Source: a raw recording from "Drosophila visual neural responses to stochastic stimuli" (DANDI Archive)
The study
The authors manipulate ion channel expression in single neuron types of the fly motion-detection circuit and ask how the timing of excitatory and inhibitory inputs sets speed tuning. Mi1 is a medulla neuron that gives excitatory input to T4, the direction-selective cells for moving light edges.

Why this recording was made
It is one of many two-photon recordings, from control flies and flies with altered channels, collected to measure neural responses to visual stimuli. This living female Drosophila overexpresses the potassium channel slowpoke in Mi1. Mi1 neurons in the optic lobe carry GCaMP6f, which brightens as calcium rises. There is one grey fluorescence panel. The clip is an excerpt (raw frames 2897-3676 of 11576), 195 frames over 0-59.69 s, about 0.31 s apart; each averages 4 raw frames, so faster changes are blurred. Times assume 13 Hz; the file also says 3 Hz, taken to be an error. Stimulus identity and times in the clip are not stored; the scale is not recorded. Horizontal stripes or uniform flicker are probably stray stimulus light. Frames appear already motion-corrected, so black margins and jumps can occur. Contrast is fixed; bleaching is uncorrected; orientation may be rotated or mirrored.
Question for this clip: does Mi1 calcium fluorescence change during the minute, where and when, and can any change be told apart from stray light, movement or noise?

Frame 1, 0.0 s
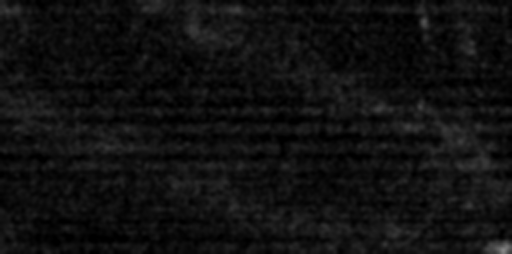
Mi1 neurons repeat once per column across the medulla, each passing signals from the outer layers to the inner layer where T4 dendrites lie. In other work, L1 releases less inhibitory glutamate when light increases, so Mi1 depolarizes; calcium then enters through voltage-gated channels and drives acetylcholine release onto T4. Mi1 responds with graded voltage changes, so its potassium channels help set how large and how long each response is. Slowpoke is a potassium channel opened by calcium and depolarization together, and extra slowpoke would be expected to speed repolarization and shorten the calcium signal, though this clip has no control fly to test that. GCaMP6f reports calcium only indirectly, with its own delay and decay.

At the start, the Mi1 neurites show low GCaMP6f fluorescence, consistent with low calcium, though weak expression or a poor focal plane would look the same. Faint diagonal bands and a few small bright spots probably mark arbor layers and individual processes or varicosities, but I cannot assign medulla layers here. The horizontal stripes cross labelled and unlabelled tissue alike, so they probably come from stray light and not Mi1 activity. A convincing calcium rise should instead follow the arbors and outlast the stripes.

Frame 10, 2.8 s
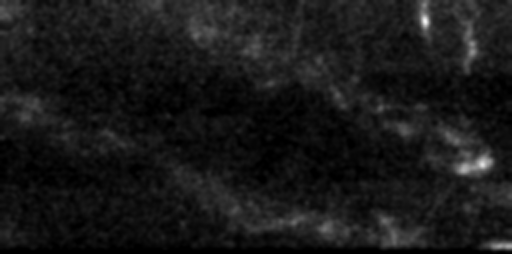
Mi1 calcium may be rising by 2.8 s, most clearly in one cluster of varicosities at the end of one arbor band. That cluster is barely visible at 2.5 s, then becomes far brighter than its neighbours, while the two arbor bands and the processes near the tissue edge brighten less. Stray light alone would not favour these structures. At 2.5 s the stripes give way to broad, uneven background of similar average brightness, so the visual stimulus probably changes one frame before the arbors brighten. A light-driven depolarization opening calcium channels could produce this rise within 0.31 s.

Movement is a serious alternative: a margin appears at 2.5 s, and by 2.8 s one process loses its faint lower stretch while another thin one appears, as if the focal plane had shifted. The arbors also brightened at 0.6 s and dimmed by 0.9 s, so brief fluctuations are common here. Sustained brightness with stable anatomy would favour calcium; this single bright frame cannot yet reveal any effect of slowpoke.

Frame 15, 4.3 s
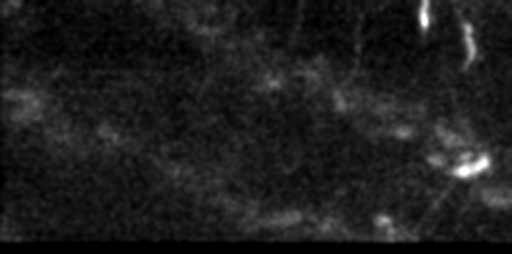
The cluster of varicosities at the end of the arbor band stays bright for 1.5 s, so its rise was not a single-frame fluctuation. It holds until 3.4 s, steps up at 3.7 s and remains high at 4.3 s. The rest of the Mi1 population follows more weakly and unevenly: both edge processes brighten further by 4.3 s, the upper band gains slightly, and the lower band fades a little near the cluster while keeping its signal at the opposite end. A lasting calcium rise of different size in different arbors is possible, since neighbouring Mi1 columns sample different points in visual space, and stray light would not select one cluster.

Drift in depth now looks at least as likely. The margin widens, a thin neurite running from the cluster comes into view, and a small neighbouring varicosity becomes distinct by 4.0 s, so the plane probably cuts these arbors differently. The brightness is sustained, but the anatomy is not stable. The plateau therefore cannot be read as prolonged calcium entry, nor as evidence for or against faster repolarization by slowpoke.

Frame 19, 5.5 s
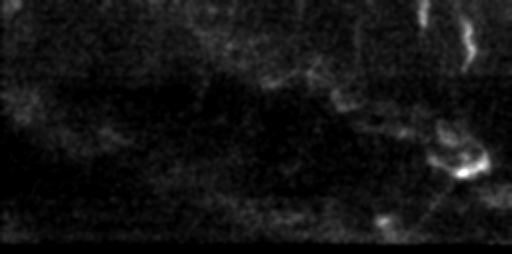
The cluster of Mi1 varicosities loses roughly a fifth of its signal after 4.6 s but stays far above its starting level, so the high phase continues while the plane through the arbor may be changing. By 5.2 s a thin bridge joins the bright varicosities to the smaller one beside them, and by 5.5 s a fine process curves up from their far end. The side varicosity I called a neighbour therefore probably belongs to the same arbor. Falling calcium would dim these swellings, but would not by itself be expected to make thin connections clearer; a shift in depth could do both.

The processes near the tissue edge also dim by 5.2 s, and one partly recovers at 5.5 s, while the lower arbor band fades. A small shared calcium decline is possible, but movement explains this equally well. Stepped darkening of the background at 5.5 s crosses labelled and unlabelled tissue, so stray light also varies, and a darker background makes thin processes stand out. This partial dip cannot be read as slowpoke-driven repolarization.

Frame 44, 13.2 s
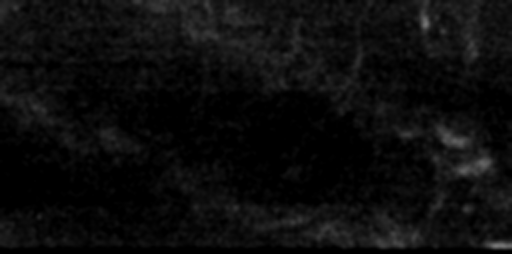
The Mi1 varicosity cluster keeps its high GCaMP6f signal until 6.8 s, loses most of it by 8.0 s and stays low through 12.3 s. Both arbor bands dim too, so calcium probably falls across much of the population. At 12.6 s the cluster more than doubles in one step, with one edge process and the bands, then all dip again at 13.2 s, in an unusually dark frame.

The stripes return at 7.4 s as the signal falls and are gone by 12.6–12.9 s as it rises, the reverse of their disappearance near the first rise. Average background is about the same with and without stripes, but without them it varies several times more from frame to frame. Mi1 calcium may therefore follow changing contrast rather than average light: in other work, a steady light step gives Mi1 a transient rise that decays to a plateau within 2 s (PMC6845231).

Depth movement still competes, because the two edge processes alternate in brightness and the cluster's upper varicosity now rivals the formerly dominant lower arc. These differences could also reflect separate calcium levels. Without stimulus times or a control fly, nothing here isolates slowpoke's effect.

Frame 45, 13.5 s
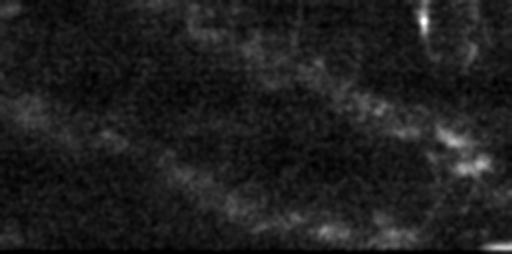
Both Mi1 arbor bands regain GCaMP6f signal within one 0.31 s step, together with the varicosity cluster and one process at the tissue edge. The upper band reappears as a beaded strip leading to the cluster, and the lower band becomes continuous. These levels match those already reached at 12.6 s, so the Mi1 population is probably recovering from a dip inside a high phase that had begun, rather than responding for the first time. Brief loss and return of light drive could lower and raise calcium this way, and GCaMP6f can rise this fast.

Stray light exaggerates the step. The unlabelled gap between the bands was nearly black at 13.2 s and is now several times brighter, and the faintest arbor signal in the dark frame may have fallen below the display floor. Even after allowing for the background, the bands and cluster roughly double. The thin curved neurites between the upper band and the tissue edge keep much the same brightness above their surroundings and are mainly hidden by the brighter background, so they do not require a depth shift. The cluster keeps its position and shape.

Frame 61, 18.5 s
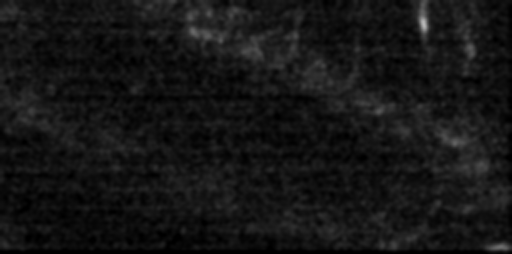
Mi1 calcium probably falls again at the end of this interval, after the varicosity cluster holds a fluctuating high level through 17.2 s. The cluster dims at 17.5 s while both edge processes stay bright. By 18.5 s those processes have faded too, and the lower arbor band is nearly lost. Reduced depolarization would let calcium channels close and calcium be cleared. The upper band is faint except at its far end, where a ring-like profile loses nothing, so columns farthest from the cluster do not share the fall.

The stripes return at 17.5 s as the cluster falls, repeating the earlier pairing, while the high phase was accompanied by broad background that changed from frame to frame. Both rises and both falls are roughly 10 s apart, which hints at a repeating stimulus, though two cycles are few. Added light cannot dim arbors, and a general loss of sensitivity would have dimmed the ring as well. Recurrent movement could still make arbors fade unequally, but structures stay in place and the thin neurites above the upper band coexist with bright bands from 15.1 to 17.5 s. The decay still cannot be attributed to slowpoke.

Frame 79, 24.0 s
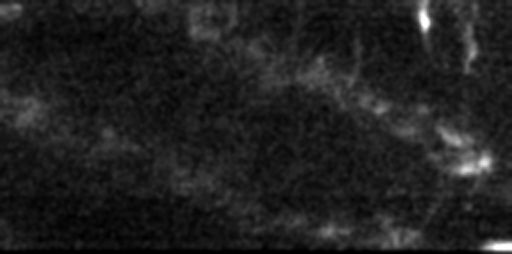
Mi1 calcium probably rises again, completing a third low-to-high transition. The varicosity cluster and arbor bands stay dim, with small fluctuations, through 22.2 s. By 23.1 s the cluster's lower arc and part of the lower arbor band gain GCaMP6f signal, and by 24.0 s the cluster, much of both bands and one edge process are clearly brighter. Depolarization that opens calcium channels across many columns would explain this spread.

Rises near 2.8, 12.6 and now 23.1 s strengthen the case for a roughly 10 s repeating drive. The stripes persist through the low phase and give way at 22.5–22.8 s to broad, changing background, shortly before the arbors brighten, so added stray light cannot explain the gain. If this light comes from the screen, Mi1 is quiet under steady light and active while light fluctuates; the pattern shown is unknown.

Recurrent depth movement remains possible: a thin neurite below the cluster reappears, and the edge processes fluctuate independently before the main rise. However, the cluster returns in the same place and shape, favouring calcium. Slowpoke's contribution stays untested.

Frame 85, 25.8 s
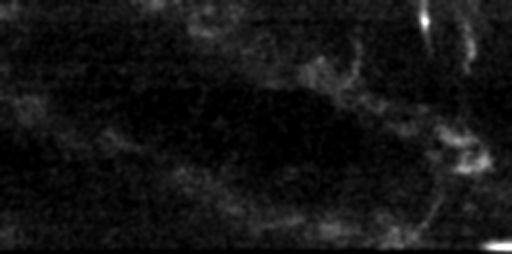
Mi1 calcium probably stays raised over this interval rather than completing another fall. The varicosity cluster and both arbor bands fluctuate but remain visible, and the cluster brightens again at 25.5 s before dimming at 25.8 s. That last drop is no larger than earlier flicker. Sustained depolarization could hold some calcium channels open, but continuing brief responses blurred by GCaMP6f decay and frame averaging would look similar.

The fluctuations are not one shared signal. Both edge processes fade by 24.9 s and recover by 25.5 s while the cluster stays bright, so these neurites either carry different calcium levels or leave focus separately. Broad dark bands shift across unlabelled tissue, so stray light also contributes.

At 25.8 s the background drops to less than half, and the cluster loses about a third of its signal even when that is allowed for. A brief dimming of the stimulus could lower Mi1 drive in this way. A bridge appears within the cluster, and the thin neurites below it and above the upper band stand out, partly because their surroundings are darker. They also gain a little themselves, so a small depth shift may add to the dip, which says nothing about slowpoke-driven repolarization.

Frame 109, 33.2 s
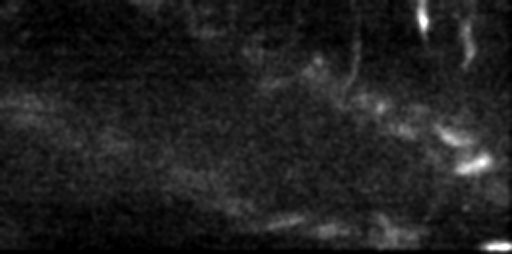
Mi1 calcium probably falls and rises again, giving a fourth high phase. The varicosity cluster dips briefly at 26.2–26.5 s, is bright again at 27.1 s, and loses most of its signal by 28.3 s along with both arbor bands. They regain it from 32.6–32.9 s. Rises near 2.8, 12.6, 23.1 and 32.9 s make a repeating drive of roughly 10 s hard to dismiss. The stripes return at 27.4 s as the arbors dim, and give way to broad, changing background at 32.6 s, just as they brighten. Added light cannot dim arbors, though reduced detector sensitivity could.

The low phase is not uniform, which argues against sensitivity loss alone. At 30.8 s, under strong stripes, one edge process, the upper band and the upper varicosity brighten, while the lower arc and lower band stay faint. This may be local calcium or a tilt in focus.

At 33.2 s the lower arc is brightest and its bridge is gone, so a small change of plane may still shape individual amplitudes. The high phases last several seconds, perhaps through repeated contrast changes, and do not isolate slowpoke's effect.

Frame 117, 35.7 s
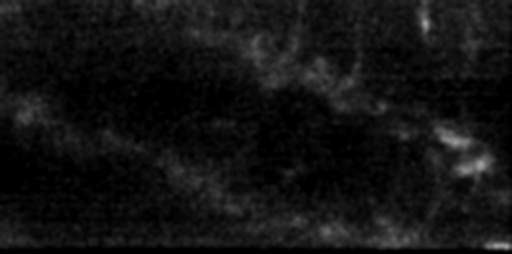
Mi1 signals diverge by region here instead of falling together. The varicosity cluster's lower arc peaks near 34.5 s and then declines steadily, losing about half its GCaMP6f signal by 35.7 s, while its upper varicosity keeps nearly all of its own. Both edge processes fade progressively from 33.5 s, and one is nearly lost. Meanwhile the lower band gains signal at the end farthest from the cluster, and the upper band peaks again at 35.4 s.

Columns viewing different parts of the stimulus could have opposite calcium changes. A tilt of the focal plane could also do this, but the thin neurites give it little support: the one below the cluster strengthens at 34.2–34.5 s while the arc is still bright, and both it and the curved one above the upper band are weaker by 35.7 s, when the arc is dim.

The background, still broad and changing without stripes, darkens sharply at 35.7 s, which exaggerates the drop. Earlier high phases lasted about 4.5–5 s, so this is probably not yet the recurring fall, and the arc's decline cannot be used as a measure of slowpoke-driven repolarization.

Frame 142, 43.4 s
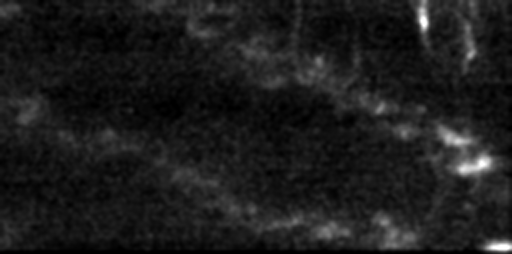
Mi1 calcium probably falls and rises again, beginning a fifth high phase on the same roughly 10 s rhythm. The varicosity cluster recovers from its 35.7 s dip and is bright at 36.3–36.6 s, so that dip was not the recurring fall. It declines from 37.2 s, and by 38.2 s the cluster, both arbor bands and both edge processes have lost much of their GCaMP6f signal, consistent with less depolarization and calcium clearance. Strong stripes return at 37.5 s, during the fall, and disappear by 42.8 s.

Recovery is staggered. The edge processes, the upper band and the upper varicosity rise by 42.8 s, and the lower arc follows strongly only at 43.4 s. This may reflect columns driven at different moments, or a small tilt in focus.

One edge process is bright by 38.8–39.4 s under strong stripes, and the ring-like far end of the upper band is at its most distinct near 41 s, in the middle of the low phase. Uniform loss of detector sensitivity therefore explains little. As at 30.8 s, the lower arc nearly vanishes while the upper varicosity persists. Without a control, slowpoke's effect remains unresolved.

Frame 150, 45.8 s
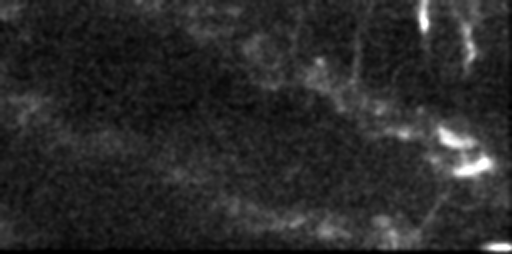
The Mi1 population probably remains in its fifth high-calcium phase, with a dip of about a second inside it instead of the recurring fall. The varicosity cluster and both edge processes lose GCaMP6f signal together by 44.3–44.6 s, then recover stepwise until the cluster is at its brightest of the interval at 45.8 s, while both arbor bands stay traceable throughout. A brief drop in depolarization and renewed calcium entry could do this: the stripe-free background is low from 44.0 to 44.6 s and jumps up at 44.9 s, and in other work Mi1 voltage rises with luminance under random flicker (PMC8891015).

Movement could also contribute. At 44.6 s, when the cluster's lower arc is faintest, a second thin neurite ending in a small swelling appears below it, and the ring-like profile at the far end of the upper band is distinct while the cluster is dim, as if the plane had tilted. Background is at its highest so far at 45.8 s and supplies about half of the arc's last step, but not the earlier recovery or the upper varicosity's full gain. The recovery cannot be used to judge slowpoke.

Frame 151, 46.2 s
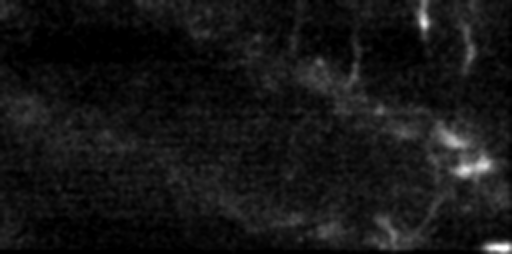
Mi1 signal drops sharply within one 0.31 s step as the light on the preparation falls. The varicosity cluster loses much of its GCaMP6f brightness, the edge processes dim and both arbor bands become faint. Unlabelled tissue darkens too, to less than half of its previous level and in broad patches, so reduced stray light exaggerates the loss. After allowing for it, the cluster, the bands and one edge process still lose roughly 30–40%. That shared loss fits a brief fall in calcium: with less light, Mi1 would depolarize less, calcium channels would close, and GCaMP6f can decay appreciably in this time.

A small change of plane probably adds to it. The cluster's lower arc resolves into two swellings, its bridge weakens, and a branched neurite near the end of the lower band takes a clearer shape. The thin neurites below the cluster and above the upper band stand out mainly because their surroundings are darker; they are no brighter themselves. Earlier high phases lasted about 4.5–5 s, making this slightly early for the recurring fall, and no stripes have returned. One step cannot establish that fall or a slowpoke effect.

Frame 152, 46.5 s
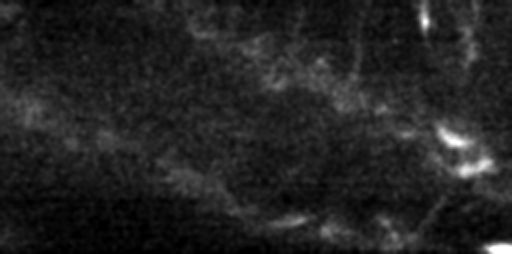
The Mi1 population probably remains in its fifth high-calcium phase, because the drop at 46.2 s partly reverses within one 0.31 s step and so was not the recurring fall. GCaMP6f signal returns most strongly in the cluster's upper varicosity and along the lower band, while the lower arc changes shape more than brightness, its two swellings merging again. The edge processes gain little, and one becomes more diffuse. Renewed calcium entry in some columns could be this fast.

Unlabelled tissue between the bands brightens about twofold, so the light has risen again, and arbors and background have now fallen and risen together. Added light lifts every structure, which accounts for much of the upper band's apparent gain, but it cannot account for the upper varicosity's rise of about half. The thin neurites look weaker mainly against this brighter background. A small shift of plane may explain the arc's change of shape. This dip and rebound is probably Mi1 following flickering light, mixed with stray light, and says nothing about slowpoke-driven repolarization.

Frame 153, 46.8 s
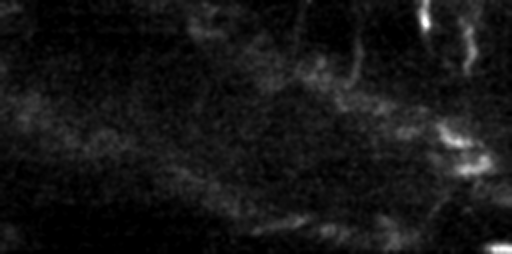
The Mi1 population shows no lasting calcium event in this step; the signal swings back partway toward its 46.2 s state as the background halves again. The cluster's upper varicosity loses much of the GCaMP6f signal it had just gained, the lower arc dims less, and the lower band weakens, while the upper band hardly changes once the background is allowed for. Less light would mean less depolarization and some calcium clearance, so part of this may be a real response to a dark moment in the stimulus.

The edge processes do not follow: both rise, and one becomes sharper along its length. Columns or compartments driven at different moments could differ this way, and so could a small shift in focal plane. The curved neurite above the upper band looks sharper mainly because its surroundings are darker.

Earlier falls began near 7, 17, 27 and 37 s, so the next is due about now and this dimming could be its start. It is no larger than the flicker of the last two steps, however, and cannot be used to judge slowpoke-driven repolarization.

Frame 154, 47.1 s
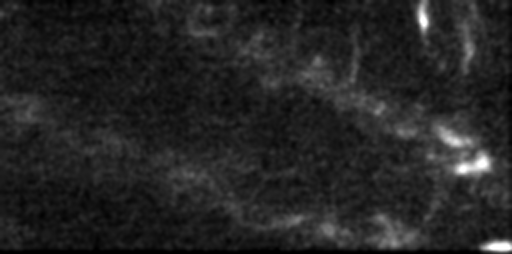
The Mi1 signal rises most in one part of one arbor. The varicosity cluster's lower arc brightens by about half, peaking at the two swellings seen at 46.2 s, while the upper varicosity gains only slightly. The lower band gains as well, especially near the cluster; the upper band barely changes, and the edge processes show no matching gain, one becoming fainter. Local calcium entry could do this within 0.31 s, since separate swellings and columns need not share one calcium level.

Unlabelled tissue roughly doubles in brightness, but the absolute change is far smaller than the arc's, so added light is only a minor part. This is the third swing in which arbors and background light move together, consistent with Mi1 following light that flickers. Movement remains an alternative for the arc, because a thin margin appears and the plane may now cut its swellings more centrally.

The dimming at 46.8 s therefore was not a clear start to the recurring fall, and the high phase probably continues. Such a local step cannot show how slowpoke shapes the response.

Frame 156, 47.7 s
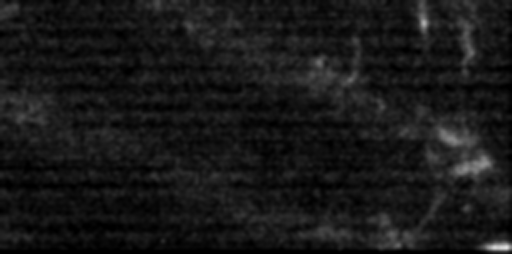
The Mi1 population has probably begun its fifth recurring calcium fall. The varicosity cluster's lower arc dims moderately by 47.4 s while both arbor bands remain traceable. By 47.7 s the cluster has lost nearly half of its GCaMP6f signal in one step, the edge processes have weakened, and the bands are much fainter, most of all in the lower band near the cluster. Less depolarization would close calcium channels and let calcium be cleared, and GCaMP6f can decay this quickly. Earlier falls near 7, 17, 27 and 37 s predicted one about now. The stripes also return, faintly at 47.4 s and strongly at 47.7 s, as the broad flicker of the last few seconds ends, so the Mi1 columns probably lose their changing light input at this moment.

Uniform loss of detector sensitivity does not fit well, because the curved neurite above the upper band and the neurite below the cluster lose much less than the cluster does. A small focal shift cannot be excluded. Two steps match the expected timing but do not yet show a lasting low phase, and the apparent decay speed cannot be credited to slowpoke.

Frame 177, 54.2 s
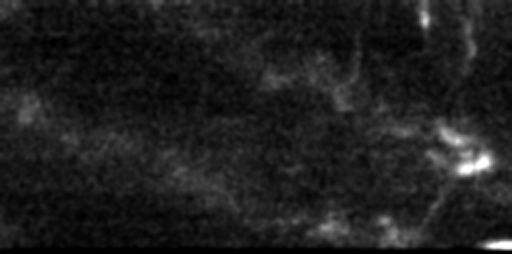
The Mi1 population completes its fifth calcium fall and enters a sixth high phase. The varicosity cluster dims further by 48.6 s and is barely visible, with both bands and edge processes, at 49.8 s. This lasting low phase confirms the fall suspected at 47.7 s. GCaMP6f signal then returns unevenly. Under the stripes, one edge process peaks at 52.0 s, the upper varicosity flickers, and the lower band brightens briefly near 51.4 s at the end far from the cluster. The stripes give way to broad, changing background at 52.6 s, and the main recovery follows: the upper varicosity and lower band by 52.9 s, the lower arc and upper band from 53.2 s, with the arc at its peak by 53.8–54.2 s. Renewed depolarization and calcium entry on the roughly 10 s rhythm would explain this.

Different calcium timing in different columns could explain the sequence, and a small change of plane may contribute. The curved neurite above the upper band and the one below the cluster fade in the low phase and return with the arbors at 53.5–54.2 s, as expected if they carry the same Mi1 signal. The arc's rise cannot reveal slowpoke's effect.

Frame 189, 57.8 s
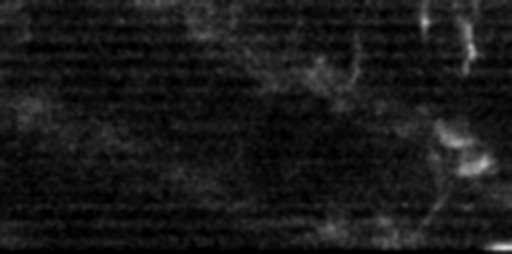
The Mi1 population holds its sixth high-calcium phase through 57.2 s and then probably starts a sixth fall, close to the 57 s predicted by the roughly 10 s rhythm. Both arbor bands stay traceable during the high phase, while the cluster's upper varicosity dips at 54.8 s and then gains GCaMP6f signal to 56.6–57.2 s. The lower arc fluctuates and ends somewhat dimmer than at 54.2 s. The two swellings may carry different calcium levels, or a slow tilt may favour one over the other.

The stripes are back from 57.5 s, replacing the broad flicker. By 57.8 s both parts of the cluster have dimmed by a third or more, one edge process has faded and the bands are weaker, consistent with less depolarization and calcium clearance. The other edge process stays bright, as do the thin neurites above the upper band and below the cluster, so uniform sensitivity loss does not explain the drop. A focal shift could still add to it. One low frame cannot show a lasting phase or slowpoke's effect.

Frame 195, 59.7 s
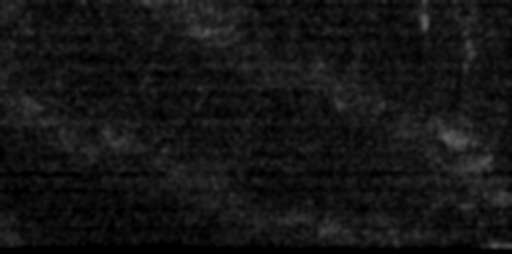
The Mi1 population completes its sixth calcium fall and stays low to the end of the clip, about 2 s, which confirms the drop suspected at 57.8 s. Much of the GCaMP6f loss comes in one step by 58.2 s, when the cluster, both bands and both edge processes dim. The cluster's lower arc then fades further, as expected if depolarization ends and calcium is cleared. The upper varicosity regains a little by 59.7 s, no more than flicker.

The ring-like far end of the upper band does not fall with the rest, so neither uniform sensitivity loss nor a general loss of focus explains the decline. The thin neurites that persisted at 57.8 s fade too, which fits falling calcium in the same cells, though some drift is possible. Stripes persist, and added light cannot dim arbors.

Over the minute, six rises and six falls about 10 s apart, each paired with a switch between steady stripes and fluctuating background, are best explained by stimulus-driven calcium in Mi1 arbors. Small movements and stray light still distort individual frames and decays, and without stimulus times and a matched control slowpoke's effect remains untested.

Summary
Mi1 neurons carry contrast signals through each medulla column to T4. In other work, light increments depolarize Mi1, calcium enters through voltage-gated channels, and acetylcholine is released. Slowpoke, opened by calcium and depolarization together (PMC8660915), should help end such responses.

Here the Mi1 arbors alternate between low and high GCaMP6f fluorescence every 10 s. Rises come near 2.8, 12.6, 23.1, 32.9, 43 and 53 s, and falls near 7.4, 17.5, 27.5, 37.5, 47.7 and 57.8 s. Each high phase lasts about 4.5–5 s, begins within a second of the stripes giving way to broad, changing background, and ends as the stripes return. Average background hardly differs between the two states, but its frame-to-frame variation is about three times larger in the high phases. Mi1 calcium is therefore probably raised by fluctuating light and low under steady light. Within high phases the arbors flicker, as at 44.3–47.1 s, partly in step with the background. The clip ends low.

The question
Yes, Mi1 fluorescence changes, and the slow cycle can be told apart from noise, stray light and most movement; single-frame steps cannot. After subtracting local background, the cluster's lower arc is about four times brighter in high phases, its upper varicosity about twice. The bands gain two- to threefold near the cluster, about 1.5-fold or less at the opposite end, and a ring-like profile at the far end of the upper band not at all. Added light cannot produce this pattern, and a uniform change in sensitivity would have altered the ring. From the second cycle on, averaged high and low phases show the same anatomy in the same place, so recurrent movement is not needed. The first high phase differs: a margin opens and the anatomy changes, so its amplitudes are less secure. Slowpoke's effect cannot be judged; two control flies in this dataset also cycle at about 10 s, so the rhythm probably belongs to the stimulus.

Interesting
First, the response is graded along both bands, strongest at the cluster end and absent at the far end of the upper band. Neighbouring Mi1 columns view neighbouring points in space, so the stimulus may cover only part of the visual field seen here. The gradient is fairly certain, the explanation a guess; a focal tilt could imitate it. Mapping receptive fields with small spots, with a calcium-insensitive red marker, would test it.

Second, within high phases a brighter background tends to be followed 0.3 s later by a brighter lower arc, edge processes and upper band. This fits other work in which Mi1 voltage follows luminance during random flicker (PMC8891015). Confidence is moderate, because frames average 0.31 s and leftover stray light can mimic part of it. Faster imaging with a photodiode record, in slowpoke and control flies, would give the response time course that slowpoke should shorten.

Third, Mi1 is low under the striped, apparently steady light. Adaptation is one explanation: in other work Mi1 calcium rises transiently to a light step and decays to a plateau within 2 s (PMC6845231). Inhibition is another. Voltage imaging during matched steady and flickering light would separate them.

